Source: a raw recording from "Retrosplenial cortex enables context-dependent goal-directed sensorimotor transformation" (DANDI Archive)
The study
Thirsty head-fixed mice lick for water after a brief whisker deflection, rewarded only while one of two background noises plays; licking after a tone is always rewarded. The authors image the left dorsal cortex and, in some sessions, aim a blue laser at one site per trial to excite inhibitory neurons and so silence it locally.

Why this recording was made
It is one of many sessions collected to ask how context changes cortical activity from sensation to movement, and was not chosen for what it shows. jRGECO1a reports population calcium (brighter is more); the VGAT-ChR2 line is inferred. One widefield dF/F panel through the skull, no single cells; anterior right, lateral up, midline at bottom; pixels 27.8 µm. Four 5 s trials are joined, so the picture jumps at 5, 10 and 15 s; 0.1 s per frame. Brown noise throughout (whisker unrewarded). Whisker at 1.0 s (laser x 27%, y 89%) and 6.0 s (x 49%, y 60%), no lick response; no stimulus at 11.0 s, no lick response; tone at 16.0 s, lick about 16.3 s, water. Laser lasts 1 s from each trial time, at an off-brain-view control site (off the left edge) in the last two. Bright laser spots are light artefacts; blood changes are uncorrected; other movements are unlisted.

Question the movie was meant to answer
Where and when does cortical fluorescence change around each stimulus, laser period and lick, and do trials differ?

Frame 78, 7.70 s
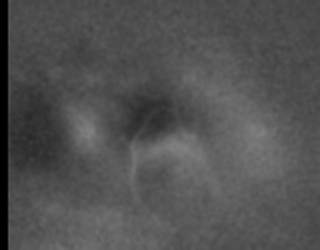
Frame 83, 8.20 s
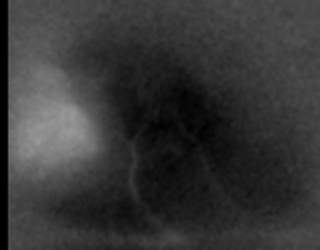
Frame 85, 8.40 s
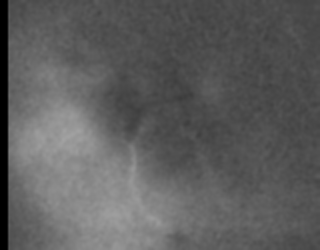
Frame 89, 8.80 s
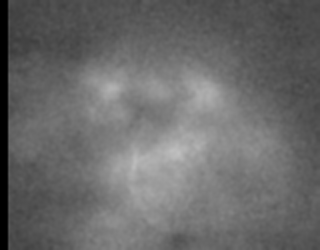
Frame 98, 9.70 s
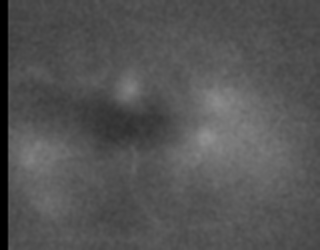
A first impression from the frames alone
A vessel stays brighter than its tissue for over 2 s after central laser, reversing its usual contrast. Seen: vessel segments show as bright lines from 7.30 to 9.70 s, most clearly on the posterior branch. In trial one (2.80, 3.40 s) and before the tone (15.70 s), vessels here look dark. Note 7 explained the bright lines as vessels changing less than falling tissue. That cannot be the whole story, because the posterior branch stays brighter than neighbouring tissue when that tissue is itself active (8.40, 8.80 s). Known: haemoglobin absorbs in the jRGECO1a bands, blue light and interneuron activation can change vessel calibre, and some interneurons constrict arterioles. Inference: a slow vascular after-effect of local silencing (constriction, less blood or altered oxygenation) could outlast the light and also feed the lingering low beside the target. A small brain shift or a baseline choice for this trial could also do it.

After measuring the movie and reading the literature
Brain surface veins brighten after nearby laser silencing
In two trials from two mice, surface vessels that look like veins became brighter than the surrounding brain for a second or more after a local laser pulse, probably because the blood in them changed, but similar changes also occur without a laser on the brain, so the laser is not proven to be the cause.

What cannot be settled here comes first. No reflectance or oxygenation was recorded, the target is not repeated, and no opsin-negative trial lights a site near these veins. Cause and mechanism are therefore inferred.

The bright vessel is real. In one of four trials, the posterior branch rises about 1% dF/F above its flanks, peaks at 8.0-8.2 s and is still positive at the splice. The change is symmetric across the vessel, about nine standard deviations beyond displaced copies of the curve, and independent of neighbouring brightness. The first reader was right that inert vessels in falling tissue cannot explain it.

It is very probably blood. The branches run medially, and in another session of this mouse they join a bright midline band, as draining veins would. Less deoxyhaemoglobin would brighten them (established haemoglobin optics). A tdTomato mouse, whose dye ignores calcium, also shows a vessel swing of +0.69, with the laser off the brain. That supports a vascular origin and at the same time weakens the case for the laser.

Did the laser cause it? One trial in another mouse resembles it closely: veins around a somatosensory target rise 0.67 against a displaced null of -0.01 +/- 0.04, with a similar delay. Across four jRGECO1a laser movies, contrast at 3-4 s exceeded +0.5 in 3 of 9 on-brain and 0 of 7 off-brain trials; one of the three was a lick trial rising during light. Two of three central targets fit; the third was rising before the light and fell after it. Against causation, this trial has a small pre-laser step, trial 4 rises late without local light, and the same vein is brighter before any laser in rec_16214106. I put laser-driven hyperaemia at about 50% and coincident fluctuation at about 35%.

An apparently opposite-going lateral arch suggested arterial filling. It survives without filtering in direction, but 3 of 23 displaced copies match it, and rec_16214006 shows no clean dark vessel. I no longer use it as main evidence against constriction; the known order, dilation before constriction, is the better argument.

Could processing have made it? A per-pixel constant baseline cannot create a within-trial change, five-frame averaging and 0.8 px smoothing cannot create a line, and joining trials only truncates it. Dividing by F0 scales vessel changes but does not create their timing. Choosing four trials from a long session can make a coincidence look specific, and this remains open.

The nearest opened paper, PMC7174996, already reports venous deoxyhaemoglobin washout on interneuron stimulation. The source passages read do not discuss vessels. Averaging every repeat of each site, with and without opsin, would decide it.

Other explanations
1. Spontaneous, arousal- or movement-linked vascular fluctuation that coincided with the laser (about 35%). For: pre-laser step in this trial; same vein at +1.45 before any laser in rec_16214106; rises of 0.56-1.3 in jRGECO1a lick trials of 16214106 and 16214013; no-laser 16214078 oscillates, largest rise 0.7; a vessel in the tdTomato mouse rises to +0.69 at 4-5 s of an off-brain-laser lick trial. Against: similar post-laser timing in two no-lick trials in two mice, and none of 7 off-brain-laser trials above +0.5 at 3-4 s.
2. Blue light dilating arterioles without opsin (about 8%). For: naive-mouse report. Against: 8 mW/mm2 here is below its 12.5-25 mW/mm2 threshold; no change in wild type in a check. The one on-brain tdTomato laser trial has a distant target, so it barely tests this.
3. Constriction or less blood in the veins, the first reader's lead (about 5%). For: interneurons can constrict arterioles. Against: in VGAT-ChR2 mice dilation comes first, constriction peaking near 20 s. The dark arch, if arterial, argues against it only weakly.
4. Motion, defocus or other artefact (about 2%): antisymmetric part 0.01. 
Laser scatter may add contrast during 6-7 s but not after. Inert vessel in falling tissue: excluded.

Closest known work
Nearest: PMC7174996 (opened in passages). SST- or nNOS-interneuron ChR2 stimulation raises HbT/HbO2 most over MCA branches, with deoxyhaemoglobin falling clearly in draining veins. Same: interneuron drive and venous washout. Differs: reflectance spectroscopy, specific interneuron classes. Left as new: only that a comparable vein signal can be seen as bright veins in uncorrected jRGECO1a silencing maps after light-off, in two trials.
PMC4933561 (opened): VGAT-ChR2 light dilates then constricts arterioles; no veins, two-photon diameters.
PMC5290324 (opened): blue light alone dilates arterioles, not veins, in naive mice.
PMC12119086 (opened): vessel calibre and oxygenation modulate GFP fluorescence; no opsin.
PMC11177117 (opened): jRGECO1a widefield with haemoglobin channels; no silencing.
Anenberg 2015 (PMC4640302, not opened; cited): GABA-neuron drive raises blood flow.
PMC11931294 (not opened, abstract only): locomotion changes large cerebral veins.

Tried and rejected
Lateral motion, flank dependence and chance ridges rejected for the bright vein. Opposite-sign arch: my filtered anticorrelation (-0.81 here; -0.54 to -0.91 in 16214106) is open to filter sidelobes. Unfiltered it stays at r -0.82, but the size fails against 23 displaced copies (3 of 23 as low). Arch segments differ: 2 of 9 outlying ones barely move and segment correlations run from +0.52 to -0.79. In 16214106 all 9 segments are darker early (-0.11 to -0.72) and most brighten later without a filter, so an opposed arch is firmer there. In 16214078 the anticorrelation is absent (-0.13 to +0.21). In rec_16214006 the search for dark vessels found only blotches, no clean arterial line. No common lag linked tissue signal and vessel contrast across movies. Shared-line registration was weak in 16214339 and 16214078; with its own vessel traced, tdTomato showed +0.69, which the shared line had understated at +0.37 to +0.42. One tdTomato vessel stayed mostly negative. First script failed on an import.

